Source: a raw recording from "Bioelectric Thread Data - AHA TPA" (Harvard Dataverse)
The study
Fibrin threads seeded with human iPSC-derived cardiomyocytes (WTC-GCaMP6f line) are made to carry excitation between pieces of heart tissue. The collection holds repeated optical mapping trials, paced and unpaced, on a few preparations; trials on one preparation are not independent. Several trials share this caption.

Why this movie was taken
One thread (crossbar) bridges two linear engineered heart tissues (upright bars), day 2 of coupling. The mould was rotated so that the tissue not paced in earlier trials is stimulated, inferred to be the left one. Left panel: raw fluorescence of voltage dye di-4-ANEPPS (grey, gamma 0.7). Right panel: -dF/F, 0-5%, black-purple-orange-pale yellow; bright = depolarised. The trigger channel records 8 pulses, the first at 0.29 s, then every 1.000 s; a pulse need not evoke a response. The whole recording, 0-8.18 s, is 409 frames of 20 ms, each averaged from 1 ms frames, so faster timing is lost. Change is against a running 2 s resting baseline, lightly smoothed and damped in dim areas. Motion is uncorrected: edge flicker or texture may be movement, and glow beside tissue scattered light. Contraction blocker use and scale are unknown.

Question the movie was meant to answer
When this tissue is paced at 1 Hz, which parts of the preparation depolarise, when, and in what relation to the pulses and each other?

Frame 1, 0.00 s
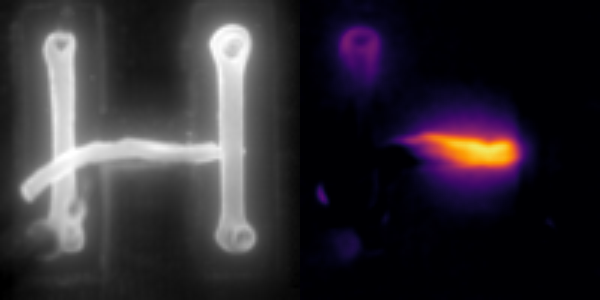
Three pieces of engineered human heart muscle are meant to act as one electrical unit here: two linear tissues and a cardiomyocyte-seeded fibrin thread that crosses the left one and ends against the right one. In working cardiac muscle, sodium and calcium currents depolarise each cell, and gap junctions pass current to its neighbours until they fire too. After two days of contact, such junctions may or may not join thread to tissue. A large tissue can also drain current from a thin thread too fast to reach threshold, so excitation may cross one way but not the other. Pacing the tissue inferred to be the left one tests whether its beats enter the thread and reach the far tissue.

The thread is already excited 0.29 s before the first recorded pulse. Its half nearest the right tissue is strongly depolarised, tapering off around mid-span. Pacing had probably begun before the recording: in two other 1 Hz trials of this preparation the thread also carries a beat at the start, while in a 0.5 Hz trial it is at rest. A spontaneous beat remains possible. The right tissue stays at baseline beside it, suggesting block at that junction or a wave yet to cross. The upper end of the left tissue shows weak signal, perhaps early or fading depolarisation, or movement. One frame cannot give the direction of spread.

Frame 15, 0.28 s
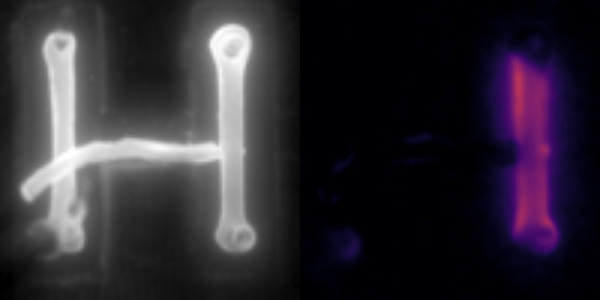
The thread hands its excitation to the right tissue, so the quiet I read as possible block was a wave yet to cross. The thread's end was already depolarised at 0.00 s, yet the tissue lights at the contact only around 0.10 s. That lag of 0.1 s or more fits source-sink mismatch: a few coupled cells must slowly charge a large resting muscle to threshold. Once it fires, the tissue regenerates the wave, which runs up and down from the junction, reaching the lower end by 0.28 s and nearing the upper one.

Behind it, the thread repolarises from mid-span toward the junction and is at rest by 0.24 s, suggesting that it was also activated in that direction. The left tissue's upper end faded first, consistent with a beat ending there, though its link to the thread was not seen. The right tissue fired before the first recorded pulse at 0.29 s, so that pulse did not cause this beat.

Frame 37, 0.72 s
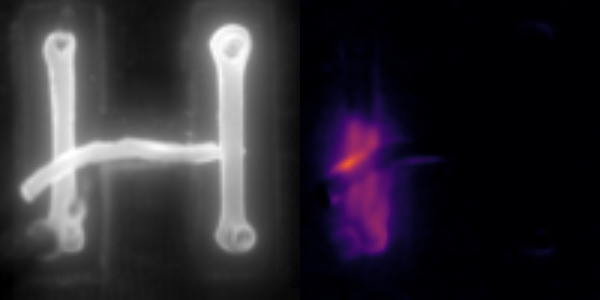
The left tissue now fires from its lower end, while the right tissue finishes its beat. Excitation first appears low in the left tissue by 0.50 s, about 0.2 s after the 0.29 s pulse. That fits slow capture near an electrode, but one response cannot exclude a spontaneous beat. The wave fills the tissue below the thread by 0.58 s, barely advances until 0.64 s, then passes the crossing by 0.72 s. The crossing segment of the thread brightens with it, so thread and tissue are probably coupled there. The added thread cells would draw current from the front, which could explain the pause. The rest of the thread is not yet excited; its faint, steady mid-span streak is probably movement.

The right tissue repolarises from the junction outward, its ends last, matching its activation order. If the previous left beat also ran upward, its upper end would recover last, as the first frames suggested.

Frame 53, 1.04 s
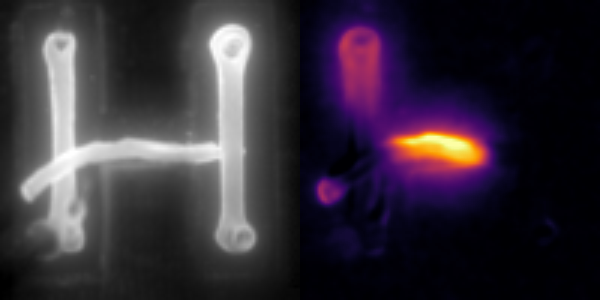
The left tissue's beat now enters the thread and is carried toward the right tissue. From the crossing, the thread cells fire in both directions: the short free stub is filled by 0.88 s, while the wave along the bridge covers about three quarters of the span by 1.04 s. In parallel, the left tissue's front reaches its upper end by 0.94 s. The thread conducts about as fast as the tissue, with no stall once it has been excited, so its cells are probably well coupled. No pulse falls in this interval, so the spread is self-propagating.

Recovery follows the wave: the lower left tissue and the crossing repolarise first, although contraction may darken the crossing, while the upper end and the stub remain depolarised longer. The right tissue is still at rest, with the wave yet to arrive. The firing at 0.00 s was probably the later stage of a similar left-tissue beat, not one begun in the thread.

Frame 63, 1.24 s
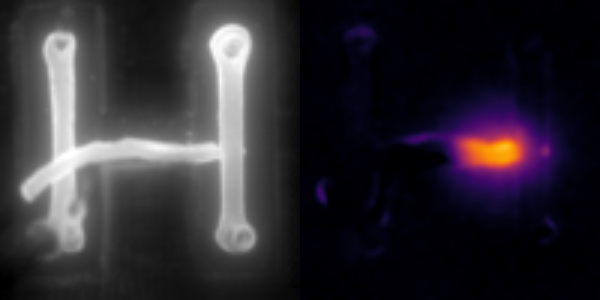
The wave reaches the end of the bridge and stalls there, because the thread must again charge a large resting muscle. Thread cells beside the right tissue are depolarised by 1.14 s, yet 0.1 s later that tissue shows no clear response. This resembles the delay in the previous beat and strengthens the source-sink explanation, although weak coupling at the contact could add to it. The faint spot across the tissue at 1.24 s may be early excitation or movement.

Meanwhile the thread repolarises from the crossing toward the contact, so the time left to drive the tissue is shrinking. The left tissue's upper end and the thread's free stub also recover, leaving mainly edge signal.

The preparation now looks much as it did at 0.00 s, supporting a left-tissue origin for that beat. The repeat comes after nearly 1.2 s, longer than the 1 s pulse interval, so beats are not following pulses at a fixed delay. The left tissue may be answering each pulse later than the last, or firing on its own.

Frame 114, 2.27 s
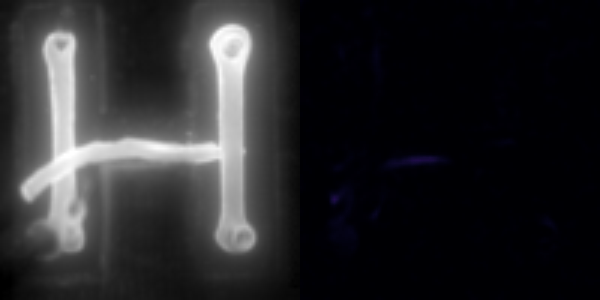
The right tissue fires after the stall, completing a full left-to-right beat. Both delays now exceed 0.1 s, yet the thread's end stays depolarised for about 0.25 s, so its current outlasts the stall with roughly 0.1 s to spare. By 1.40 s excitation has spread both ways from the junction, leading slightly on the thread-facing side, while the thread has already repolarised. That side recovers first at the junction by 1.58 s, and the ends last, by 1.92 s. The still-depolarised tissue does not re-excite the thread, whose sodium channels are probably not yet fully recovered. The spot across the tissue at 1.24 s coincides with a small nub, so it may be the thread's tip, with the thread crossing the tissue rather than ending against it.

All the muscle then rests until 2.27 s; the faint mid-span streak is probably movement. No left-tissue beat follows the 1.29 s pulse, ruling out 1:1 capture. That pulse came about 0.8 s after the tissue's last onset and may have met incompletely recovered cells. The left tissue has now been silent for over 1.7 s. Intermittent capture is likelier than free spontaneous firing, because in an unpaced trial of this preparation the right tissue starts the beats, singly or in pairs roughly 4 s apart.

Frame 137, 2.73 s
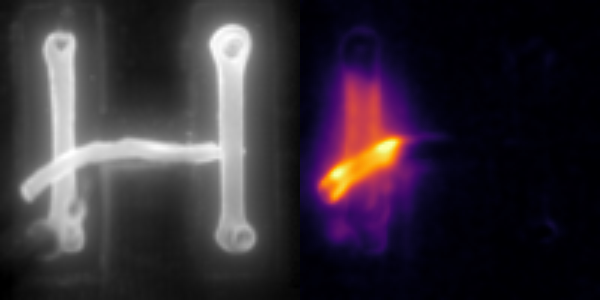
The left tissue begins a second beat from its lower end and follows the earlier route. Its lower cells are at rest at 2.35 s and depolarised by 2.43 s. By 2.49 s excitation fills the tissue below the thread, slows until about 2.57 s, then passes the crossing by 2.65 s. The repeated slowing fits the extra electrical load of the thread cells, although the overlying thread may also hide part of the front. Excitation then nears the tissue's upper end while the thread fires both toward its free tip and into the bridge, again supporting coupling. The lower tissue is already repolarising, and the right tissue remains at rest, not yet reached.

Onset follows the 2.29 s pulse by about 0.1 s, compared with nearly 0.2 s for the previous beat. After a rest of almost 2 s the pulse is probably captured: when this preparation is paced at 0.5 Hz, every pulse is answered from the lower left tissue about 0.1 s later. Capture of alternate pulses remains possible, and the longer delay of the previous beat suggests that a less rested tissue responds more slowly.

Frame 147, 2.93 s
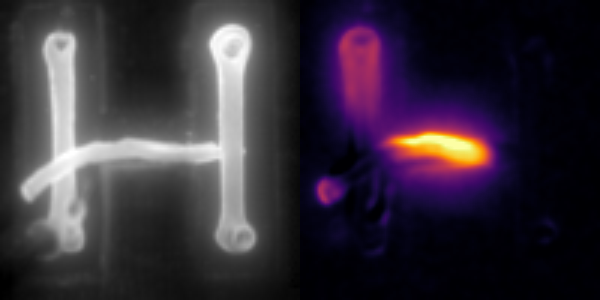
The second left-tissue beat is now crossing the bridge, repeating the first beat's path. As each thread segment fires, current through gap junctions brings the next to threshold. The front advances evenly, with no visible stall, from just beyond the left tissue to about four fifths of the span in 0.2 s. Meanwhile the left tissue's front fills its upper end by 2.83 s, at a similar speed. No pulse falls in this interval, so the spread is again self-propagating.

Recovery follows the same order. The lower left tissue and the crossing repolarise first, leaving a depolarised stretch of thread that has detached from its source, while the upper end and free stub, activated later, are still recovering. The crossing darkens below baseline, probably because contraction shifts it. The front overtakes the faint mid-span streak without any change in pace, which fits movement rather than early excitation.

The right tissue remains at rest; the slow step at its contact is still ahead.

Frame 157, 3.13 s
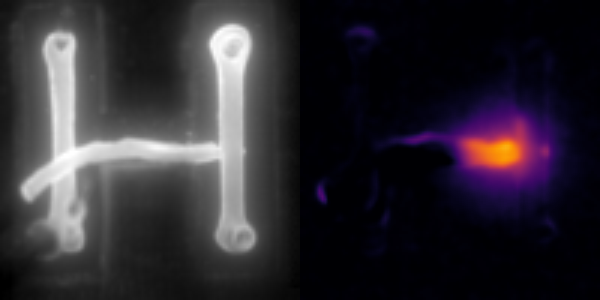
The second beat completes the bridge and, after another stall, begins to excite the right tissue. The wave reaches the contact by about 2.99 s and edges slightly into it by 3.03 s, then holds there through 3.09 s. By 3.13 s depolarisation is extending up the tissue's thread-facing side, so the delay is again about 0.1 s. This start comes before the pulse due at 3.29 s, so it is best explained by drive from the thread.

The repeated pause, after smooth conduction along the thread, places the slow step at the junction. Thread cells there probably stay near plateau long enough to feed the resting muscle. Their signal weakens from 3.03 s, through repolarisation, current drain or both, as recovery approaches from the left.

The nub across the tissue brightens by 3.09 s, just before the visible spread. Its recurrence at this stage favours early excitation of a thread tip, but contraction of the thread could also tug it. The left tissue has recovered apart from faint edge signal; the dark patch under the recovered bridge is probably contraction.

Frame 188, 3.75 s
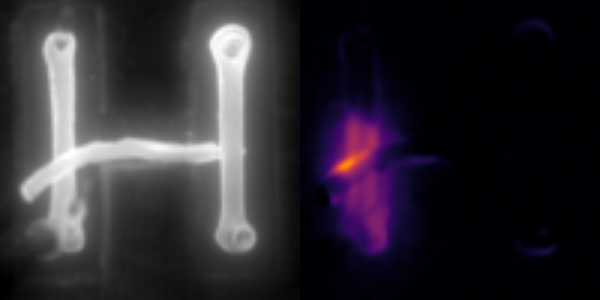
The right tissue completes its thread-driven beat, and the left tissue starts a third beat about 1.1 s after its second. From the junction, regenerated excitation runs both ways, its upward front again leading along the thread-facing side, and fills both ends by 3.45 s. Recovery begins at the junction while the ends are still depolarised, leaving only faint end signal by 3.75 s. The nub brightens and fades with the tissue around it, favouring electrical activity over tugging alone.

The left tissue's lower cells fire between 3.45 and 3.55 s; the wave fills the part below the thread by 3.65 s and is above the crossing by 3.75 s, with crossing thread cells strongly depolarised. The bridge was at rest at this onset, so the right tissue did not trigger it.

This onset follows the 3.29 s pulse by about 0.2 s, twice the delay seen after the long rest. Two successive pulses preceding beats rule out steady alternate capture. The pulse came only about 0.9 s after the tissue's previous onset, so a slow response of incompletely recovered cells explains the longer delay better than spontaneous firing, which in an unpaced trial of this preparation began in the right tissue.

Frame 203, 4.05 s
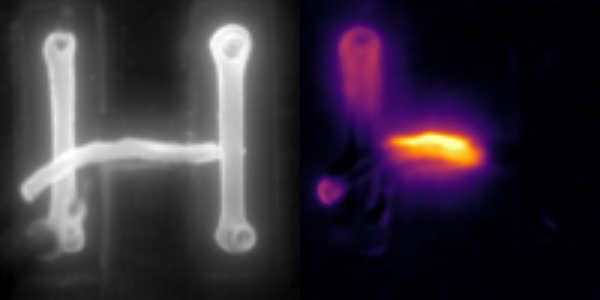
The third beat runs through the thread by the same route as the first two, so a wave following the last by only about 1.1 s still conducts. It takes about a tenth longer to travel the bridge than the second beat, which followed a rest of almost 2 s. Thread cells had therefore regained most but probably not all of their excitability, as expected if some sodium channels were still recovering. From the crossing they fire toward the free tip, filling the stub by about 3.85 s, and into the bridge, where the front covers about three quarters of the span by 4.05 s without stalling. The left tissue's front reaches its upper end by 3.95 s. No pulse falls in this interval, so the spread sustains itself.

Recovery follows activation: the lower left tissue first, then the crossing, leaving depolarised cells at the stub's tip and in the bridge. Cells at the crossing stay depolarised for roughly 0.2–0.25 s, although contraction, which probably darkens this region, blurs the end. If cells at the far contact behave alike, their plateau would outlast the earlier 0.1 s stalls, explaining how a thin thread can still excite the right tissue, which remains at rest.

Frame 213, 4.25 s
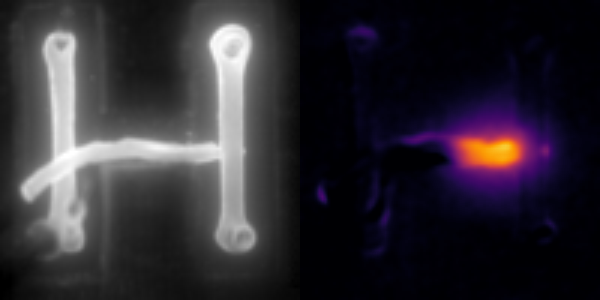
The third beat reaches the end of the bridge and stalls there again, with current from the thread cells presumably still charging the larger muscle. The front advances steadily to the contact by about 4.15 s, then barely moves through 4.25 s while the right tissue shows no clear spread, only faint edge signal. This is before the pulse due at 4.29 s, so the thread's progress needs no new stimulus.

The nub beyond the tissue brightens by 4.25 s, about when a wave continuing at the thread's own speed would arrive. This favours a thread tip extending across the muscle, with excitation passing along the thread while the muscle around it lags. Contraction tugging the nub remains possible.

Behind, repolarisation follows at roughly the front's speed, consistent with similar plateau durations along the bridge, although contraction probably darkens the recovered half. The left tissue's upper end and the stub recover, leaving the depolarised thread end to supply the drive. That end is beginning to weaken.

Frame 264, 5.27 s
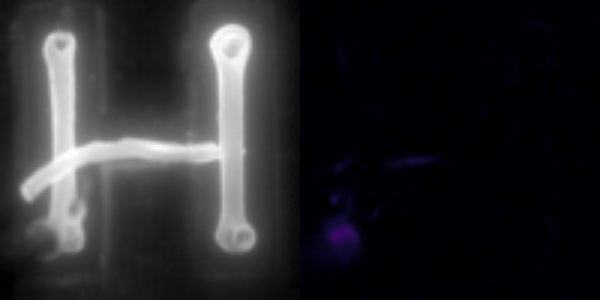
The thread drives the right tissue to fire for the fourth time, counting the beat already under way at the start. By 4.41 s regenerated excitation runs both ways from the junction, leading upward along the thread-facing side as before, so the pulse at 4.29 s probably did not cause it. The nub outshines the muscle around it, still compatible with a thread tip. Recovery starts on the thread-facing side of the junction by 4.59 s, while the far side and both ends remain depolarised; the ends finish by about 4.93 s.

No left-tissue beat follows the 4.29 s pulse, a second clear miss, so pacing does not capture steadily. Both misses come about 0.8 s after the onset of a beat that was itself late, which fits incomplete recovery near the electrode. A faint signal grows from 4.93 to 5.27 s beside the left tissue's lower end, but it lies in blurred, out-of-focus material outside the muscle, while the muscle itself stays near rest. It is therefore probably drift or movement rather than pacemaker-like depolarisation.

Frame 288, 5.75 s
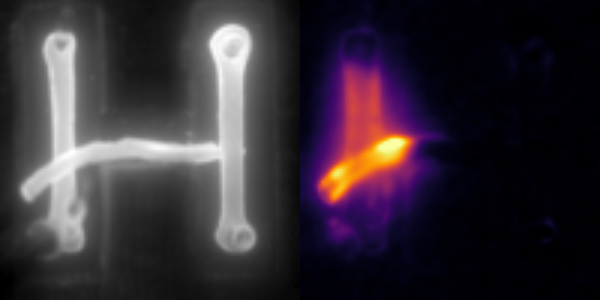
The left tissue fires a fourth beat from its lower end, answering the 5.29 s pulse promptly after almost 2 s of rest. Its lower cells stay near rest through 5.35 s and are depolarised by 5.43 s, 0.06–0.14 s after the pulse. Over successive pulses, a short delay is followed by a longer one, then a miss, then a short delay again. This resembles 3:2 Wenckebach-type capture, in which incompletely recovered cells respond later each time until one pulse fails. One full cycle is little evidence alone, but another 1 Hz trial of this preparation shows the same behaviour, with delays that lengthen until a pulse fails and then begin short again.

Excitation fills the tissue below the thread by 5.51 s. By 5.59 s muscle just above the crossing is lit while most of the thread there is still dark, so the thread probably hides part of the front and fires slightly after the muscle. By 5.75 s its cells have carried excitation into the free stub and the start of the bridge. The lower tissue is recovering; the right tissue remains at rest.

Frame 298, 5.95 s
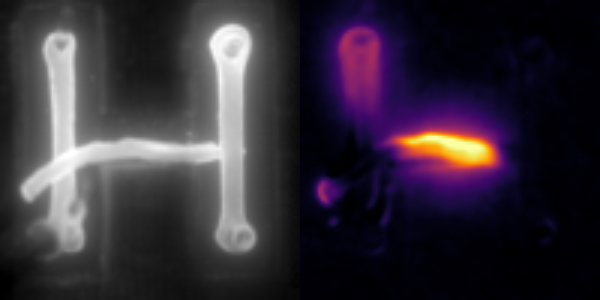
The fourth beat now runs along the bridge as a self-contained wave, since the lower left tissue and the crossing that launched it are already repolarising. The thread's front advances without a stall from about a quarter to five sixths of the span in 0.2 s, with no pulse in this interval, while the left tissue's upper end fills by about 5.83 s.

At 5.95 s depolarised cells occupy nearly two thirds of the bridge. At the front's speed, that corresponds to roughly 0.22 s of depolarisation per cell, matching the duration seen at the crossing, although contraction probably darkens the recovered edge.

This beat follows about 1.9 s after the third, and it travels the bridge about a tenth faster than the third did after only 1.1 s, so longer rest lets the thread cells recover more fully. From onset to this stage it saves only about 0.04 s, too little to explain the 0.1 s change in pulse-to-beat delay, which must therefore arise mainly at the left tissue's starting site. The stub's tip is still recovering; the right tissue remains at rest, the slow junction still ahead.

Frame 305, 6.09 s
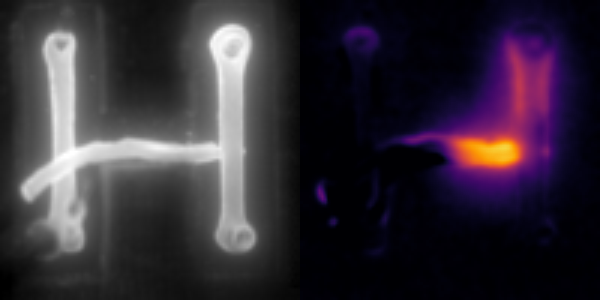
The right tissue fires on its own this time, before the thread can drive it. A faint signal appears in its upper third by about 5.99 s, while the thread's wave is still just short of the contact and the muscle between them is at rest. It grows and spreads toward the upper end and down toward the junction, mainly along the thread-facing side, so it is a propagating beat rather than movement. No pulse falls near it; the last was at 5.29 s. Cells there probably drifted to threshold spontaneously, about 1.6 s after the tissue's previous beat. Drive from the thread may normally pre-empt such a focus, though a similar rest before the second beat produced no visible one.

The thread's wave reaches the contact by 6.01–6.05 s and holds there. The two excitations are converging, so my expectation that the slow junction would start this right-tissue beat was wrong. The nub brightens by 6.09 s while adjacent muscle is mostly quiet, again favouring a thread tip. The lower right tissue remains at rest.

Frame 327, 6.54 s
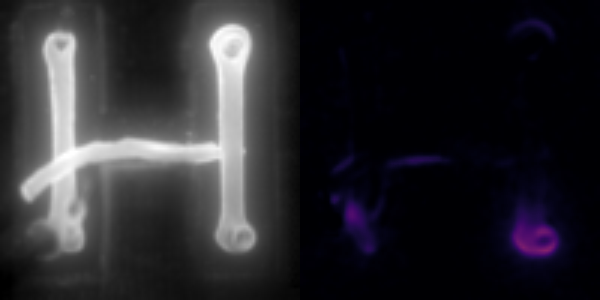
The right tissue completes a beat that probably has two sources, its own upper focus and the thread. By 6.18 s the upper end is filled and excitation extends below the junction without a visible stall; it nears the lower end by 6.24 s and fills it by 6.32 s. The upper shaft recovers first, before the junction, reversing the usual order and confirming the high origin. The lower half, however, fires about 0.15 s after the thread's wave reached the contact, the same lag as when the thread drives the tissue alone. The descending front also arrives at about that time, so a fusion beat is likely, though the thread's share cannot be separated. Its cells repolarise at the contact by about 6.24 s and are not re-excited by the still-depolarised muscle, probably because they remain refractory.

The left tissue starts its fifth beat at its lower end between 6.46 and 6.54 s, with the bridge at rest, so the right beat did not trigger it. The delay after the 6.29 s pulse, 0.17–0.25 s, again follows a short one, as at 3.29 s. This strengthens 3:2 Wenckebach-type capture, which predicts failure of the 7.29 s pulse.

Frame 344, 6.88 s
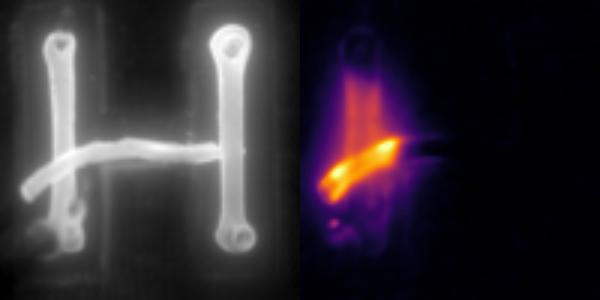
The fifth left-tissue beat climbs past the crossing and recruits the thread. The muscle below the thread is depolarised by 6.66 s, but the visible front hardly advances until 6.70 s. By 6.76 s muscle above the crossing is firing, while most of the overlying thread is still dark apart from its upper edge. Strong depolarisation then fills the crossing segment by 6.82 s, and the stub and start of the bridge by 6.88 s. This repeats the fourth beat's order: thread cells fire slightly after the muscle, probably because current must pass through a limited number of contacts to bring them to threshold. The thread hiding part of the front remains a simpler explanation for the pause itself.

Above the crossing the muscle conducts steadily toward its upper end, while the lowest cells repolarise. The mid-span streak gives way to a dark band ahead of the thread's front, supporting movement as its cause. The right tissue's lower end has recovered by about 6.82 s, leaving that muscle at rest before the thread's wave arrives.

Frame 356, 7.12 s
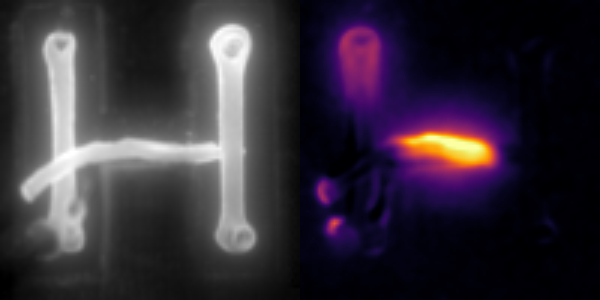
The fifth beat crosses the bridge while the right tissue's upper focus stays silent. As each group of thread cells fires, it excites the next, and the front moves evenly from about a sixth to about four fifths of the span in 0.24 s, with no stall and no pulse in between. The left tissue's front fills its upper end by 7.00 s at a similar speed.

Recovery follows from behind: the crossing repolarises by about 7.04–7.08 s, after roughly 0.25 s of depolarisation, leaving active cells in the bridge, the upper left tissue and the stub's tip. Contraction probably deepens the darkening at the crossing.

At this stage of the fourth beat the right tissue was on the verge of firing itself, about 1.6 s after its previous activation there. Now it shows only faint edge signal, about 1.1 s after that self-started beat. Its focus has probably not yet drifted back to threshold, giving the thread's wave a chance to arrive first.

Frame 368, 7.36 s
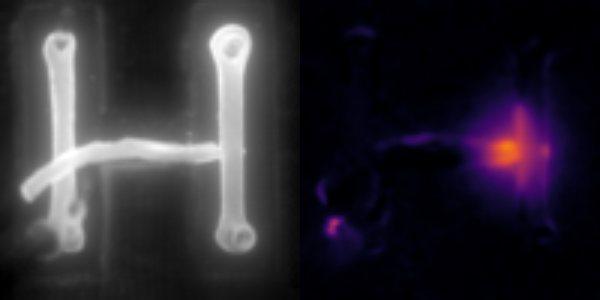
The thread recaptures the right tissue, whose upper focus stays silent, so left-to-right transmission survived the beat that started on the far side. The wave reaches the contact by about 7.20 s and stalls there through 7.28 s. By 7.32 s depolarisation creeps up the tissue's thread-facing side, and by 7.36 s it runs both ways from the junction. The delay is again about 0.1 s, little different after a rest of only 1.1–1.2 s, so the load of the muscle and its coupling probably set it more than incomplete recovery does.

The nub is already brightening by 7.28 s, before both the visible spread and the 7.29 s pulse. With the origin at the contact, this makes direct stimulation by that pulse unlikely. Recovery has swept most of the bridge, leaving only the weakening thread end depolarised. When the tissue begins to fire, that end still has somewhat under 0.1 s of its 0.25 s depolarisation left, a modest margin.

The left tissue has recovered and shows no response 0.07 s after the pulse, too early to test the predicted failure, since delays have reached about 0.25 s.

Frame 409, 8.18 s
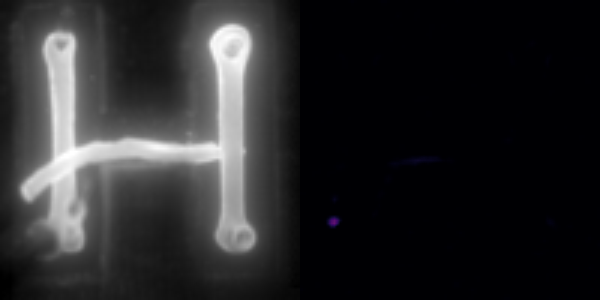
The left tissue ignores the 7.29 s pulse, so the predicted failure is met: it stays at rest through 8.18 s, although earlier responses came within about 0.26 s. Misses at 1.29, 4.29 and 7.29 s, each after a long delay, now make 3:2 Wenckebach-type capture the best explanation, probably because cells near the electrode recover incompletely. The beat under way at 0.00 s would fit too, if pacing had already begun. Another trial of this preparation at the same rate captures every pulse after about 0.06 s, so 1 Hz itself is not too fast for this muscle. Here the stimulus was probably close to threshold, although its strength is not recorded.

The right tissue meanwhile completes its thread-driven beat. Regenerated excitation fills most of the shaft by 7.50 s, its upward front leading on the thread-facing side, and both ends by 7.64 s. Repolarisation starts at the junction and finishes at the ends, leaving the muscle at rest by 8.04 s. The thread, already recovered at 7.50 s, is not re-excited, and the upper focus stays silent.

The persistent spot lies in the blurred material beside the lower left tissue and never spreads, so it is probably movement rather than excitation.

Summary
Left tissue, thread and right tissue work as an electrical relay. The left tissue fires five times from its lower end (about 0.5, 2.4, 3.5, 5.4 and 6.5 s). Each beat climbs the muscle, enters the thread at the crossing and fills both its free stub and the bridge, while the left tissue's upper end also fires. The thread conducts evenly, about a tenth slower after short rests, its cells staying depolarised for roughly 0.25 s. The wave then stalls at the right tissue for about 0.1 s, probably while a few thread cells charge a large resting muscle. The right tissue then regenerates the wave in both directions.

Including a beat already in the thread at 0.00 s, right-tissue responses begin near 0.1, 1.3, 3.1, 4.3, 6.0 and 7.3 s. The thread drives all but the 6.0 s beat, which starts in the right tissue's upper third before the thread can excite it; the lower half of that beat is probably shared with the thread. Recovery usually follows activation order, and all the muscle is at rest by 8.18 s.

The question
Largely answered. All three pieces depolarise, in the order left tissue, crossing, bridge, right tissue (about 0.46–1.55, 2.4–3.4, 3.5–4.6 and 6.5–7.6 s). From left onset to the first right-tissue spread takes about 0.75–0.8 s. The beat begun near 5.4 s also crosses the bridge, but the right tissue fires first (5.97–6.09 s).

Pulses at 0.29, 2.29, 3.29, 5.29 and 6.29 s are followed by left beats after roughly 0.2, 0.1, 0.2, 0.1 and 0.23 s; those at 1.29, 4.29 and 7.29 s are not. This excludes 1:1 capture and fits 3:2 capture. Other trials of this preparation support pacing over spontaneous firing: at 0.5 Hz every pulse is answered at a steady 0.1 s or so, and in an unpaced trial every beat starts in the tissue that is on the right here. The electrode position and stimulus strength are not recorded.

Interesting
1. Left-beat intervals alternate near 1.9 and 1.1 s, with short delay, long delay, then failure. This suggests Wenckebach-type capture from incomplete recovery near the electrode. Confident: another 1 Hz trial shows delays lengthening from 0.08 to 0.27 s over four pulses, as well as a missed pulse after an earlier run of lengthening delays. A third trial captures every pulse at about 0.06 s, so the stimulus here was probably near threshold. Test: vary pulse strength at fixed rate.

2. The thread stalls at the right tissue by a similar time after short and long rests, while the nub beyond fires about 0.08 s after the wave reaches the contact in every beat, even when the muscle is excited from above. Source-sink load or weak coupling probably sets the delay, with the nub a thread tip crossing the muscle. Fairly confident in the electrical activity, moderately in the cause. In the unpaced trial excitation crosses the bridge the other way, so transmission is possible in both directions. Test: map at 1 ms, image connexin 43 and vary thread width.

3. The right tissue's upper third fires alone near 6.0 s, and the lower half follows the thread's arrival by the usual lag, so the two waves probably fuse. The upper third is also where most beats in the unpaced trial begin, which supports a spontaneous focus that thread drive usually pre-empts. Confident in the origin, less in the pre-emption, since about 1.8 s between earlier right beats revealed no focus. Test: cut the thread and record longer.

